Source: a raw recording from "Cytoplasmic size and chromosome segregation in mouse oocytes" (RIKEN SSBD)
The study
The authors artificially decrease or increase the cytoplasmic volume of mouse oocytes, film controls alongside, and ask whether cytoplasmic size matters for the acentrosomal spindle and for chromosome behaviour in meiosis I.

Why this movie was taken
It is one of many recordings of single live oocytes collected to compare cytoplasmic sizes. Whether this oocyte was halved, doubled or a control was not recorded. Confocal. Left panel: fluorescence, maximum projection of 11 planes 4 µm apart; green (EGFP channel) is probably spindle microtubules and magenta (mCherry channel) probably chromosomes, both inferred because the archive names no markers. Right panel: transmitted light, middle plane only. 200 frames, about 5.03 min apart, 0 to 1000 min; 0.119 µm per pixel, field 53 µm. The stage at the first frame is not recorded. Whole-field jumps are probably the microscope re-centring on the chromosomes. Smoothed, gamma 0.8, one fixed contrast per channel, so a weak channel can show mostly background; bleaching is uncorrected. 25 frames are missing and black. Depth is lost in the projection. The recording was not selected for what it shows and may be uneventful.

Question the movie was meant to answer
How do the green and magenta signals change in shape, arrangement and position over time in this oocyte, and does anything divide or separate?

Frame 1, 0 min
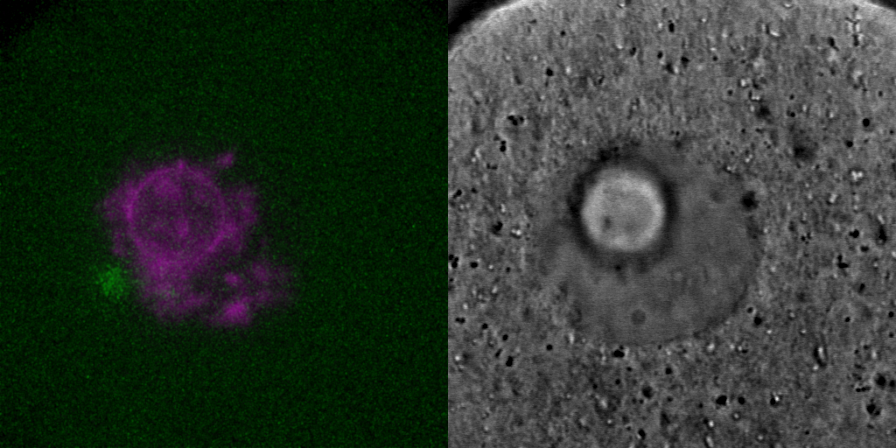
This is a fully grown mouse oocyte still in prophase I arrest, its nucleus (the germinal vesicle) intact. In transmitted light the nucleus is a smooth, organelle-poor area roughly 25 µm wide within granular cytoplasm, holding one large, compact nucleolus of about 10 µm. The presumed chromosome marker forms a rim around that nucleolus and clumps across the nucleoplasm. This resembles the "surrounded nucleolus" arrangement, which in other work marks transcriptionally quiet oocytes competent to resume meiosis.

The presumed microtubule marker is mostly diffuse, as expected if most of the tubulin or microtubule-binding protein is unassembled or spread through the cytoplasm. Its one bright focus lies at the nuclear margin and is probably a microtubule-organizing centre (MTOC). Mouse oocytes lack centrioles; after CDK1 activation dissolves the nuclear envelope, their many MTOCs normally fragment and, with microtubules nucleated around chromosomes, build a ball that becomes a bipolar spindle. Paired homologues then align over several hours, the spindle migrates to the cortex, and anaphase I sends half of them into a polar body.

The study asks whether cytoplasmic volume, which sets the supply of spindle components and dilutes nuclear factors, alters this assembly and the fidelity of segregation. Here no spindle or individualized chromosomes exist yet, and the oocyte's size class is unknown.

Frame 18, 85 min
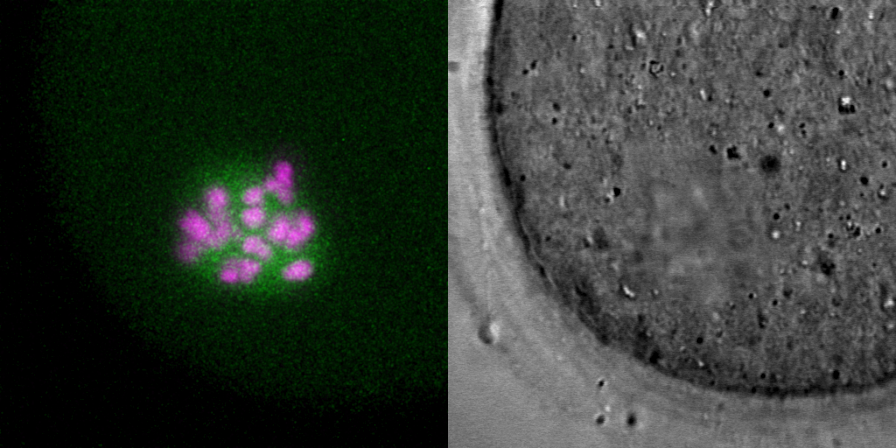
The oocyte has resumed meiosis: its germinal vesicle broke down and it is now in prometaphase I, with microtubules assembling around condensed chromosomes. The nuclear boundary and nucleolus were still present at 30 min but gone by 35 min, a switch-like change expected when CDK1 disassembles the lamina and nucleolus. The chromatin, already drawn into coarser clumps, collapsed in the same interval into two dense masses; its brighter marker fits compaction, though continued reporter expression could add to it.

The two masses merged into one cluster by 50 min, and by 70 min a microtubule cloud lay mainly along one side of it. At 85 min, rounded bodies, probably bivalents, sit apart across about 16 µm within a wider cloud. Growing microtubules are probably pushing and sorting them, perhaps helped by chromosome-generated RanGTP and MTOCs. The cloud has no clear poles, and the chromosomes are unaligned. This separation is individualization, not homologue segregation. The initial MTOC-like focus is not followed, possibly having left the imaged depth.

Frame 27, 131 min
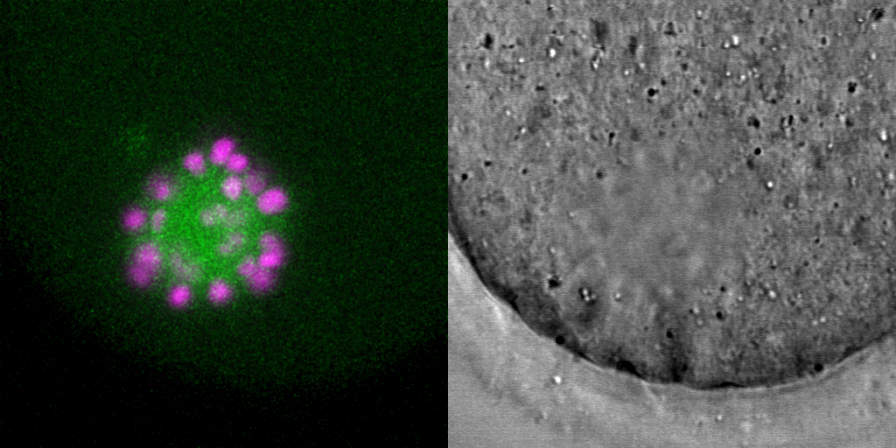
The oocyte is still in early prometaphase I, and its chromosomes are spreading onto the surface of a growing microtubule ball. The presumed bivalents occupied a cluster about 16 µm wide at 85 min. Between about 101 and 131 min they moved progressively outward, and most now ring a brighter microtubule core about 20 µm across, with a few dimmer ones projecting over its middle.

Polymerizing microtubules, probably with plus-end-directed chromokinesins pushing on chromosome arms, would drive this. In other mouse oocytes, such outward movement precedes a "prometaphase belt" around the forming spindle, which favours later biorientation. Here the ring could be that belt seen end-on or a shell flattened by projection.

A faint microtubule patch a few micrometres outside the ball, visible from 116 min, may be a cytoplasmic MTOC. No poles have formed, nothing has segregated, and the ball's centre remains about 18 µm from the nearest visible cortex, so migration has not evidently begun.

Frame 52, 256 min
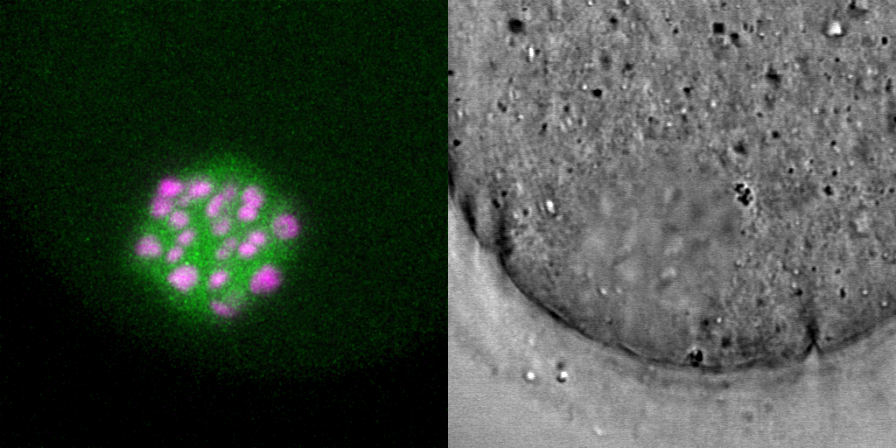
The microtubule ball has become a barrel-shaped, apparently bipolar spindle, and the chromosomes have gathered into a broad belt around its middle. The ring persisted to about 151 min and opened by 171 min. From 191 to 236 min the spindle extended beyond the chromosomes on two opposite sides, and the belt became clearer, about 21 µm wide and 11 µm deep. Several bivalents lie lengthwise along the spindle axis, so opposing pulls on homologous kinetochores are probably stretching them, though biorientation is likely incomplete. Motors such as kinesin-5, sliding antiparallel microtubules apart, probably drive this elongation; no sharply focused poles have formed.

By 256 min the chromosomes cover a rounded area within a shorter microtubule outline. The spindle has probably tilted toward end-on, although loss of alignment cannot be excluded; nothing has segregated. The suspected MTOC patch is last seen near 171 min, perhaps captured by the spindle or out of depth.

The spindle centre is now roughly 14 µm from visible cortex, too small a change to establish migration. A narrow cortical fold, present from about 151 min, is not a division furrow around segregating chromosomes.

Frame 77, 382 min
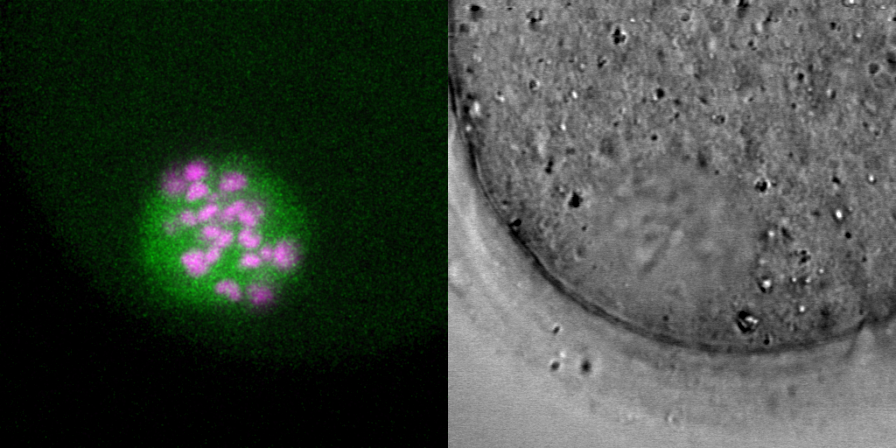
The oocyte remains in prometaphase I, and its spindle has probably rolled back toward a side view, with the chromosomes again forming a broad belt. From 256 to about 342 min they still covered a rounded area, with several around its edge and others across the middle. By 362 to 382 min they lay in an oblique band about 20 by 10 µm, with microtubules exposed on both sides. This return supports the earlier tilt interpretation over lost alignment, although real congression could contribute.

Several bivalents at 362 min are elongated across the belt, and faint streaks in transmitted light at 382 min run the same way, consistent with spindle fibres pulling homologues toward opposite poles. The belt is still too loose for a metaphase plate, and no chromosome sets have separated.

One broad pole region now faces the nearest cortex, but the spindle centre is still about 13 µm away, so migration is not established. The cortical folds have flattened, leaving only a small notch, so they were transient deformations.

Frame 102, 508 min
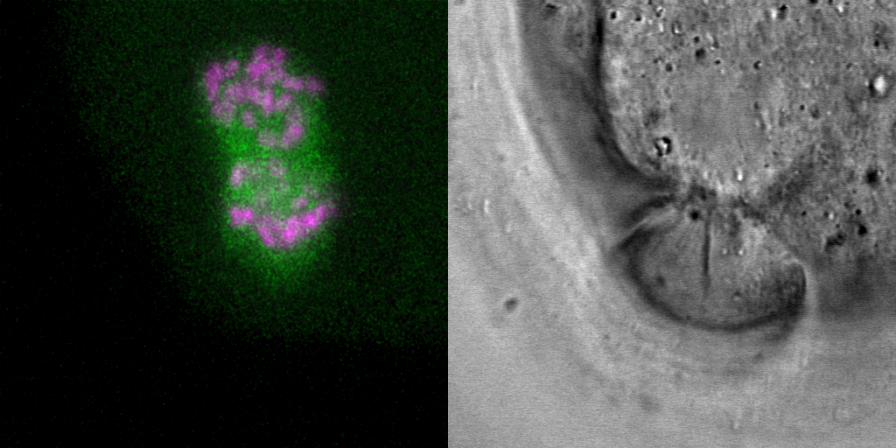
The oocyte has entered anaphase I: homologues parted between 497 and 503 min and by 508 min form two loose sets centred about 13 µm apart, with microtubules between them. The belt was spread out again at 402 to 422 min, so 382 min was not a stable side view. From 467 min the bipolar spindle came into side view, and the chromosome belt thinned from about 11 to 8 µm by 497 min. Bivalents stretched along the axis, some about 7 µm long, now fill most of that depth. This is a metaphase I arrangement with homologues probably under tension, although less tilt contributes to the thinning. APC/C activation then probably freed separase to cleave arm cohesin.

The cortex bulged within the next 5 min, forming a protrusion about 20 µm wide with a pinched base. In other mouse oocytes, CDK1 inactivation also triggers F-actin polymerization that drives the spindle into the cortex and makes it protrude during anaphase (PMC6168559). Here the nearer set only overlaps the neck and base of the bulge in projection, so it is not established that chromosomes have entered it. Chromosomes still trail toward the midzone, and missegregation cannot be judged in projection.

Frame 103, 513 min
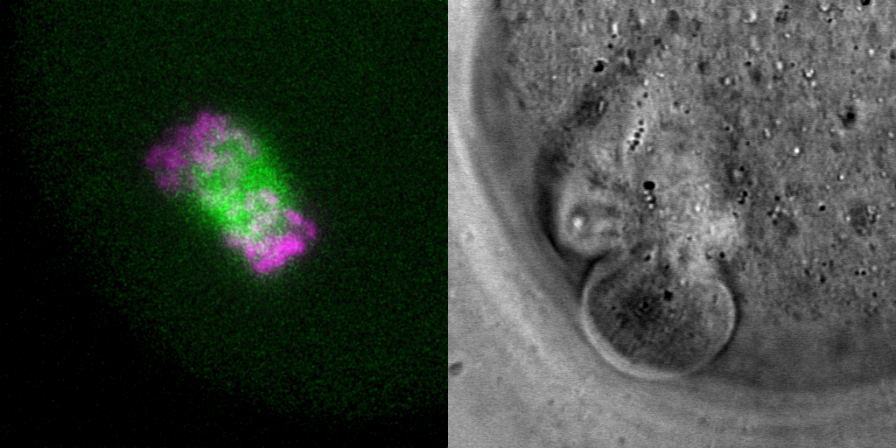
The oocyte has progressed through anaphase I, its chromosomes gathering at opposite ends of a bundled central spindle. The bodies in each set now merge into tighter masses, and microtubules that extended beyond the set nearer the protrusion at 508 min are no longer evident there; a brighter midzone remains between the sets. Shortening kinetochore fibres have probably drawn the chromosomes to the poles while crosslinkers such as PRC1 bundle overlapping microtubules. Paler chromatin still overlaps the midzone, so lagging remains possible. The sets' centres are about 12 µm apart in projection, against 13 µm before, giving no evidence of further separation.

The spindle has turned by roughly 30° and now lies oblique to the protrusion, with the brighter set near its base and the dimmer set beside the adjacent cortex. The neck looks wider and a smaller bulge has appeared beside it, perhaps from uneven cortical contractility, although a refocused or rotated oocyte could explain both. Nothing yet shows which set, if either, will enter a polar body.

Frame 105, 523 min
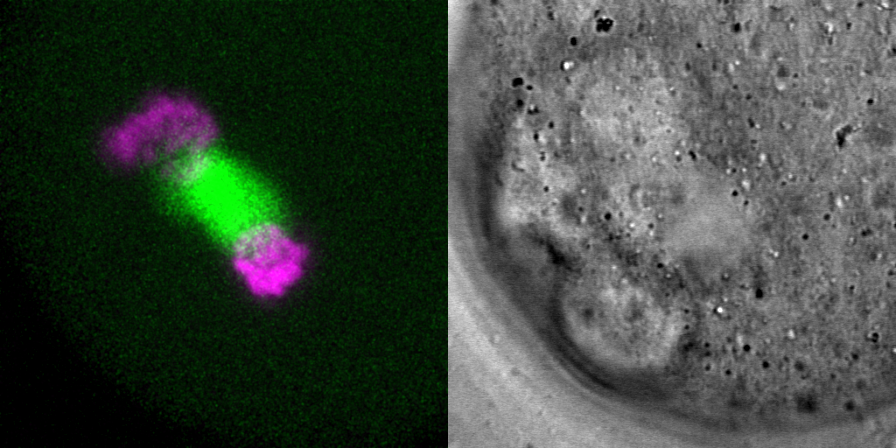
The oocyte has moved into late anaphase I: its chromosome sets are being driven apart while the central spindle condenses between them. Their centres separate from about 12 to 15 to 20 µm, roughly 0.8 µm/min. Spindle elongation (anaphase B) probably drives this, with sliding motors acting on antiparallel microtubules, although reduced tilt in depth could add apparent length. The microtubule signal brightens into a compact midzone, consistent with PRC1-type bundling. Chromatin has cleared from its middle, so the paler material at 513 min was probably trailing chromosomes that have since caught up. No obvious bridge or laggard remains, but correct chromosome numbers cannot be inferred.

The set nearer the broad lobe is compact; the other is wider and dimmer, perhaps lying deeper. Neither set occupies the lobe, and in projection the spindle runs nearly parallel to the adjacent cortex, so that lobe is so far a cortical bulge without chromosomes. A cleft persists beside it, but refocusing obscures whether it is deepening, and cytokinesis is not established.

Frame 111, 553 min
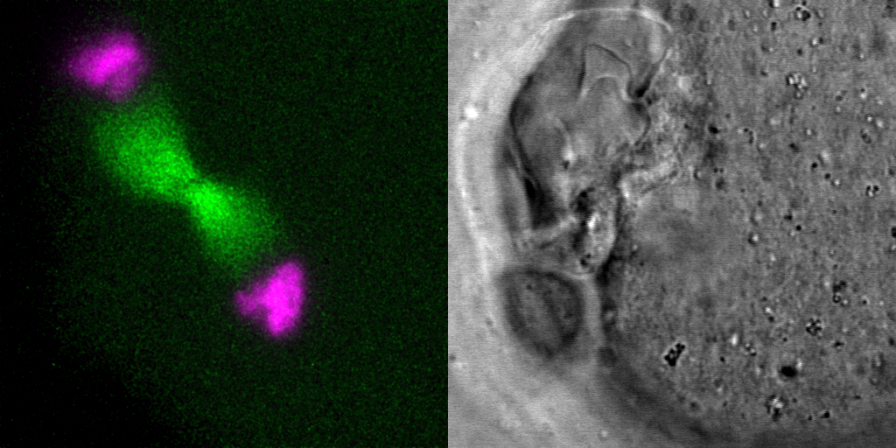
The oocyte is now in late anaphase to telophase I, and a cytokinetic furrow is probably squeezing the central spindle into a midbody. The chromosome sets move from about 20 to 34 µm apart, at roughly 0.9 µm/min until 533 min and then 0.3 µm/min, so anaphase B is slowing as each set compacts. The spindle waist appears by 533 min and narrows from about 6 to just under 4 µm, giving an hourglass, as expected when an actomyosin ring closes on PRC1-type bundles. Microtubule signal has left the chromosome sides, and no chromatin bridge is visible.

The waist now overlies the boundary between the granular oocyte and a pale, folded lobe. The distal set, which lay away from the first bulge, overlaps this lobe, probably the forming first polar body; the other stays over oocyte cytoplasm. Abscission is not shown. The rounded lobe that bulged first contains no visible chromosomes, and its profile shrinks from about 13 to 10 µm, so it is probably a cortical bleb or cytoplasmic fragment from excess contractility.

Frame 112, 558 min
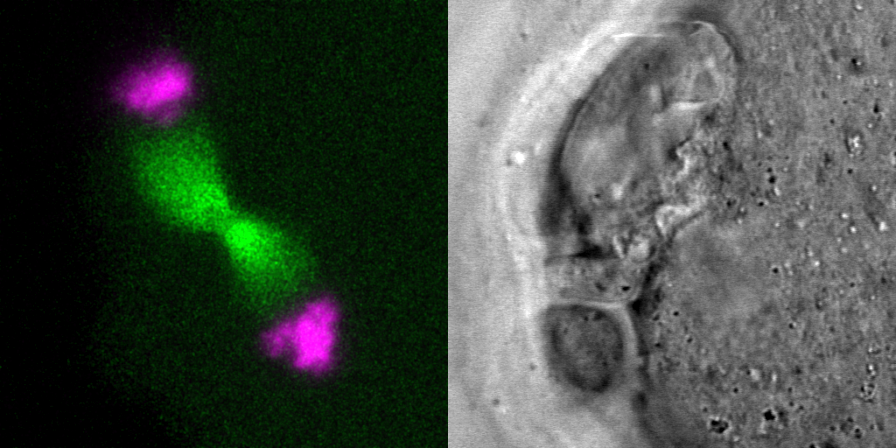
The oocyte is in telophase I, and spindle elongation has nearly stopped: the chromosome sets stay about 34 µm apart, after separating at roughly 0.3 µm/min up to 553 min. Antiparallel sliding has probably stalled as the central spindle is compacted at its waist. That waist remains just under 4 µm wide, so the furrow has not measurably tightened. Microtubules still run continuously through it between two flared halves, consistent with an early midbody and giving no sign of abscission.

The pale lobe changes more: its deep internal folds largely flatten into a smoother, elongated dome, perhaps as cortical tension falls or cytoplasm fills it, although a small focus shift could hide folds. The waist still projects onto its refractile boundary with the oocyte, and the distal chromosomes onto its outer part, supporting its identity as the forming first polar body. The neighbouring chromosome-free lobe stays about 10 µm across, with no further evidence of shrinkage.

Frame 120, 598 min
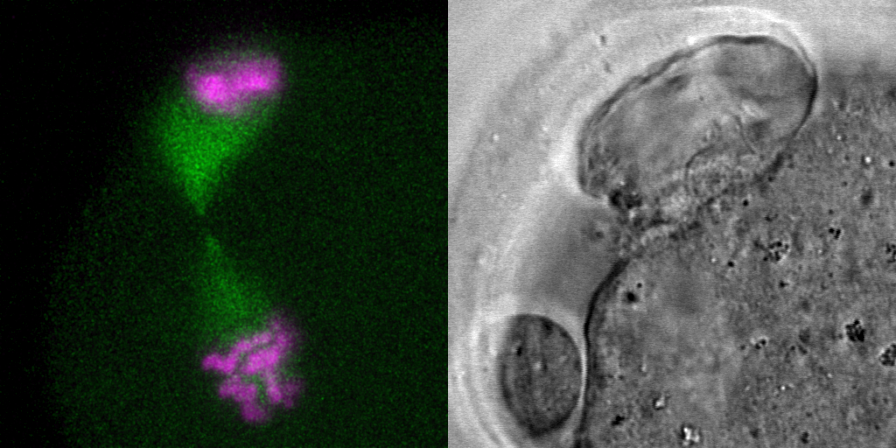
The oocyte is in late telophase I and is dismantling its central spindle, while the chromosomes it keeps open from a compact mass into separate bodies. Up to 583 min the microtubules still run through a waist about 3.5 µm wide with a bright focus on its oocyte side. That focus dims from 588 min, and by 593 min only a thread about 1 µm wide joins two cones. At 598 min the thread has lost detectable signal over about 2 µm. Depolymerization or severing at the midbody is likely, although a dense midbody can exclude label, so abscission remains unproven.

The sets stay about 34 µm apart, so elongation has stopped. From 588 min the retained set loosens, and by 593 min it resolves into rods and threads, probably dyads separating without forming a nucleus as CDK1 activity rises toward meiosis II; the distal set remains a blurred plate, perhaps deeper.

That plate now overlies a smoother, rounded lobe about 30 by 16 µm, with the gap at its base, strengthening its identity as the first polar body. The chromosome-free lobe looks detached in this plane, favouring a cytoplasmic fragment over a bleb.

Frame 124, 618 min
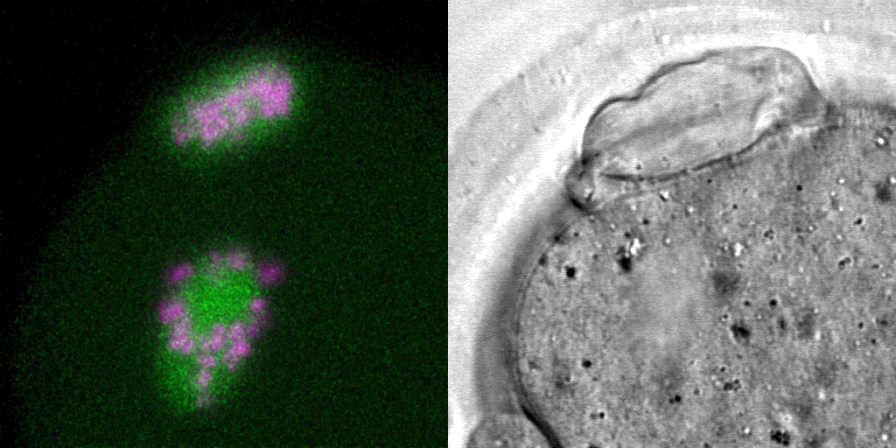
The oocyte has entered meiosis II directly, rebuilding a spindle around its retained chromosomes without an intervening nucleus. From 603 min its chromosomes separate into rounded bodies, presumably dyads, and by 618 min they surround a bright new microtubule ball, together about 15 by 19 µm. High CDK1 activity and chromosome-driven nucleation, perhaps through RanGTP, probably explain this; reorganization within 20 min contrasts with the hours taken in meiosis I. No bipolar spindle is clear, so prometaphase II fits best.

The central spindle is gone: the retained set's cone fades by about 608 min, and the distal one shrinks by 613 min. Microtubule signal now surrounds the polar-body chromosomes too, which resolve into smaller bodies, so they have not obviously decondensed either.

The sets draw closer, from 34 to about 26 µm, largely as the polar body flattens from 16 to about 11 µm thick. Its boundary with the oocyte is now smooth and nearly continuous, supporting completed furrowing, but abscission is unresolved.

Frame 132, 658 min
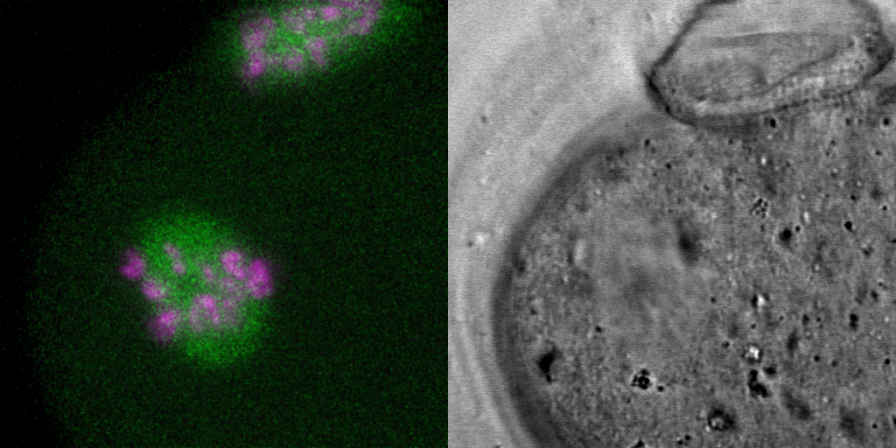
The oocyte has organized its meiosis II microtubule ball into an apparently bipolar, barrel-shaped spindle, and its chromosomes are congressing. By 633 to 638 min microtubules extend beyond a chromosome belt on two sides, so antiparallel-sliding motors such as kinesin-5 have probably elongated the ball. A few presumed dyads remain near the polar-body-facing end; the most distant one closes from about 15 to 7 µm from the belt by 653 min, consistent with kinesin-driven transport and kinetochore capture. At 658 min the chromosomes cover a rounder area, about 17 by 11 µm, within a shorter spindle. As in meiosis I, tilt probably explains this better than lost alignment, so metaphase II is not established.

The spindle lies about 17 µm from the nearest lateral cortex in the focal plane. The oocyte's full outline extends a few micrometres beyond that section, so cortex above or below may be closer, and a deep position is not established.

The polar-body chromosomes also spread into a ring of separate bodies around a microtubule core by 653 min. The polar body has probably retained enough CDK1 activity and tubulin for partial spindle assembly, but no poles are clear.

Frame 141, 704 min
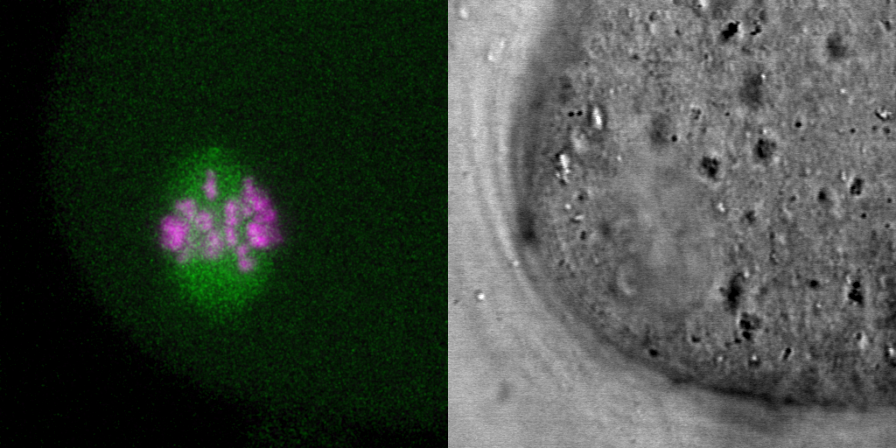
The oocyte remains in prometaphase II, with a bipolar spindle turning as its chromosomes stay in a loose belt. At 663 and 673 min microtubules extend beyond the chromosomes on opposite sides. The chromosomes again cover a rounder area around a microtubule core at 688 to 693 min, then form a belt about 14 by 11 µm across a 20 µm spindle at 704 min. This return favours repeated tilting over lost alignment. Several presumed dyads are rod-like or paired along the spindle axis, consistent with sister kinetochores being pulled toward opposite poles. One remains about 5 µm off the equator, so metaphase II is not established, and no sister sets have separated.

The spindle also moves away from the polar-body chromosomes, from about 32 to 37 µm by 673 min. By 704 min it lies about 16 µm from the oocyte's outline seen from above, but the focal plane through it is about 6 µm smaller in radius than that outline. The spindle is therefore probably well off the oocyte's equator, perhaps within 10 µm of cortex above or below. Actin-driven cytoplasmic flow could carry it there, but oocyte rotation could also change these distances. The polar body then leaves the field; its chromosomes were still individualized when last seen clearly at 673 min.

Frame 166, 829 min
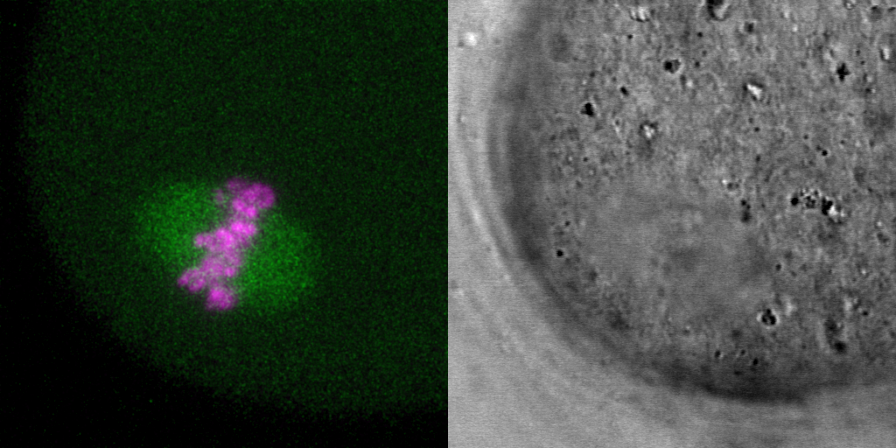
The oocyte has completed most of meiosis II congression and now holds a metaphase II-like spindle. The chromosome belt thins from about 10 µm deep at 704 min to 7 µm by 714 min. It broadens again to 9 µm at 719 to 724 min while rods, probably dyads, stand off the equator, then returns to 7 µm by 744 min as they join it, presumably through kinetochore pulling and chromokinesin pushing. It is thinnest, about 5 µm, at 774 and 819 min. A broader view at 809 min is probably tilt. At 829 min it is about 6 µm and still ragged, so full alignment is not established.

Broad microtubule caps flank the plate in a spindle about 22 µm long. Their fading could be bleaching. No sister sets separate, consistent with the cytostatic arrest in which Emi2 restrains APC/C in other unfertilized mouse eggs.

The spindle axis turns by about 40° by 744 min, swings partly back, and turns about 30° more after 819 min, lying roughly parallel to the nearest lateral cortex for much of the interval. It stays about 15 to 17 µm inside the outline seen from above, but the focal plane is some 6 to 9 µm smaller in radius, so cortex above or below is probably closer, perhaps 4 to 10 µm away. That would fit the subcortical position actively maintained in metaphase II eggs (PMC8448345).

